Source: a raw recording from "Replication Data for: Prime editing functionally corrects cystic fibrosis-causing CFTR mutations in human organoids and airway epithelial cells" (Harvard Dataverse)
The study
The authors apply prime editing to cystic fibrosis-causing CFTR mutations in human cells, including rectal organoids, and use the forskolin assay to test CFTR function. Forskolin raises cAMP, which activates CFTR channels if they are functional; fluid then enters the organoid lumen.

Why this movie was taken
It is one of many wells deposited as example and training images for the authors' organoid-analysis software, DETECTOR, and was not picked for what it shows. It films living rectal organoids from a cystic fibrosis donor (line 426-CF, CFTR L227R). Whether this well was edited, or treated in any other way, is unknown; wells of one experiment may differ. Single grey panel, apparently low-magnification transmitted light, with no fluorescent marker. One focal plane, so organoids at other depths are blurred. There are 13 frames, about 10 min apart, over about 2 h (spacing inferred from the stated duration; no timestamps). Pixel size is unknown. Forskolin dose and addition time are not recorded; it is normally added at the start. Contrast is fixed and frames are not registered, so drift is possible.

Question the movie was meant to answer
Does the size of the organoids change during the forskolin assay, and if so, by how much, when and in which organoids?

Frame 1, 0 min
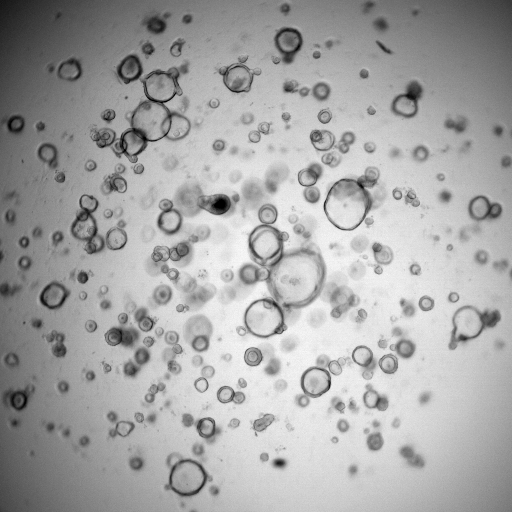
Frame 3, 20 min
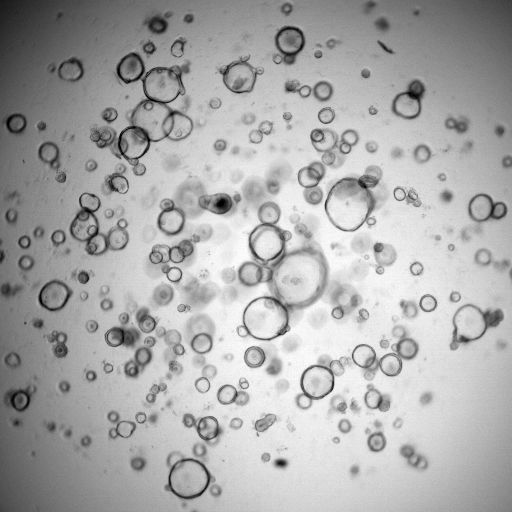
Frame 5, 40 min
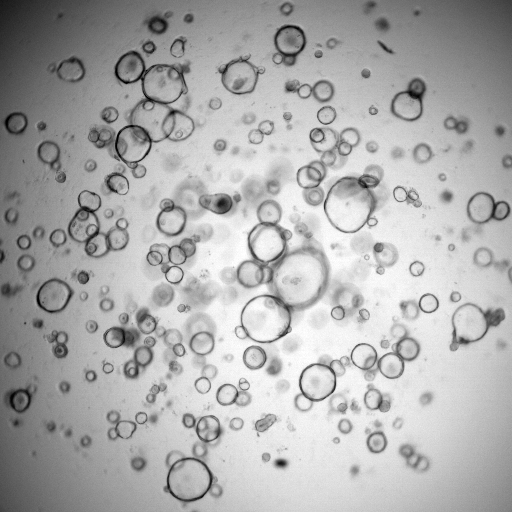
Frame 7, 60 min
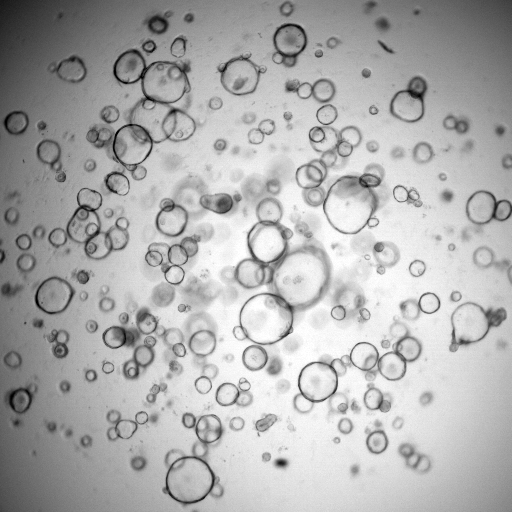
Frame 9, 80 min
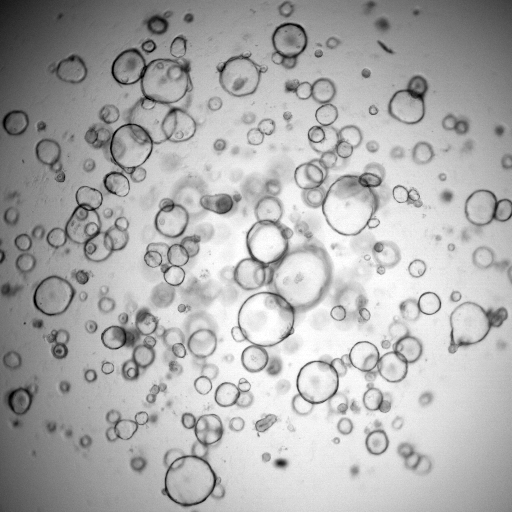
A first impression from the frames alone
The packed dark core pales and appears to round up and broaden inside an outline that does not enlarge. Seen: the core is nearly black at 0 min, clearly paler by 30-40 min and mid-grey by about 70 min, then roughly level. In late frames the grey core looks like a rounded body with a darker rim and fills more of the wide end, while the pear's outer outline stays sharp and about the same size. Known: forskolin-driven secretion should bring fluid into a lumen if CFTR works. Inference: fluid may be diluting or loosening packed dead cells in an inner lumen, with the room coming from wall thinning or compaction. If so, an outline-based assay would score a secreting organoid as a non-responder. Loss of absorbing material or a change in refractive index could also cause the paling.

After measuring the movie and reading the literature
Dark organoid core clears without the organoid growing
While neighbouring organoids grew two- to three-fold in area, the black centre of one pear-shaped organoid faded to grey in about an hour without its outline growing; one other dense organoid in three wells did the same, and the cause is untested.

The decisive tests of cause cannot be made here: treatment is unknown, and no well is known to lack forskolin or to have CFTR blocked. What follows is a measured change with an open mechanism, seen in two bodies.

A pear-shaped organoid starts with a core so dark that 64 pixels are recorded as zero. Within about an hour it fades to mid-grey and levels off. Central optical density falls from at least 2.3 to 0.36, and integrated density in a disc following the organoid falls to 0.31. Early frames are clipped, so the true fall is larger. Its outline goes from 20.65 by 33.5 to 20.0 by 33.0 px, while seven neighbours reach 2.5-3.3 times their starting area.

Focus, drift or exposure do not account for most of it: debris and two small solid bodies vary by at most about 15%, and the right edge stays sharp. But the pear's outer zone is somewhat darker in frame 1, its lower rim gradient dips from 53 to 43, and its narrow end pales from 0.28 to 0.17, so part of the loss is organoid-wide or from a blurred neighbour.

The reported broadening is weak. Dark areas at fixed grey shrink; the half-height edge first retracts 1 px and ends 2-3 px wider, which a fainter uncovered body could explain.

A diluted absorber would keep its integral. It does not, even on a linear scale (0.64), so strict dilution is rejected. Loosening of scattering contents is my best guess at about 40%. Change in depth or orientation, leakage from a dying organoid, and refractive-index change remain open; single-plane 8-bit images cannot separate them.

The fading is uncommon among dense bodies. Of 20 automatically found dense bodies with stable area in three wells, 1 faded by more than half, and 19 stayed at 0.84-1.16; adding the pear, which the screen missed, gives 2 of 21. Many of these are debris or blurred. The other case, an oval at position 9, also shrinks and reorients. A third dense body pales while clear lumens open and it grows, the ordinary route. Position 10 gave none.

So nothing shows that the assay missed a secreting organoid. The nearest opened work is the clear/dark lumen distinction in pancreatic organoids (PMC11269295); lumen-fraction measures already address some cases where size misleads (PMC10937908). The source paper could not be opened. After a limited search I found no report of core fading at a non-growing outline.

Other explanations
1. Change along the optical axis (flattening, rotation, settling, or growth in depth), about 25%. For: one focal plane; the position-9 oval changes orientation and shape as it pales. Against: the pear keeps its shape and a sharp edge. Not excluded.
2. Loss of material by leakage or degradation in a dying organoid, about 15%. For: integrated OD falls and both outlines shrink. Against: no plume seen.
3. Optical change in living cells or medium (refractive index, cell volume, temperature, medium addition), about 15%. For: starts in the first interval; the narrow end pales too. Against: most area-stable dense bodies in the wells do not fade.
4. Strict dilution of a conserved absorber, below 5%: integral ends at 0.31, or 0.54-0.64 under lenient grey scaling.
5. Focus, drift, exposure or display artefact as the main cause, below 5%: control objects vary by at most about 15%.

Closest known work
Nearest opened: PMC11269295 (passages), mouse pancreatic cancer organoids with translucent 'clear' lumens formed by fluid intake and 'dark' lumens filled with cells or debris. Same: dark bright-field interior read as cells or debris, clear space as fluid. Differs: growth over days, no forskolin match in the passages read, no core fading inside a fixed outline seen in them. Left as new: fading of a dense core within 1-2 h at non-growing outline, in 2 bodies, mechanism unknown.
PMC10937908 OrgaSegment (opened in passages): CF intestinal organoids; lumen fraction (SLA) and ROMA report CFTR function, and swelling underestimates rescue in pre-swollen organoids. Same: size alone can miss function. Differs: measures size and lumen area, not core opacity.
PMC12777511 (opened in passages): CF rectal organoids with shrunken lumens and densely packed intracellular mucin granules; its CF line does not respond to forskolin. Differs: fixed-cell mucin staining.
PMC11271379 (listing only, a check, not opened): anion transport and colonic mucus expansion; a lead only.

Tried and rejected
Threshold outline of the pear: merged with blurred neighbours early, false shrinkage; replaced by edge distances. Frame-dependent OD mask: replaced by a registered disc with pedestals. Dark-spot list: many entries are walls of swelling organoids moving through the window. Near-zero control rising to 1.84 (signal 2.5): ignored. Automatic screen: detects the position-9 oval as a positive but misses the pear; candidates whose area changed by more than 20% (21 of 41) were set aside, several because regions merged or split, so their ratios are not interpreted; only 30 of 41 were displayed. Hand-picked tracks at (403,27) and (236,198) jumped to other objects and were discarded.

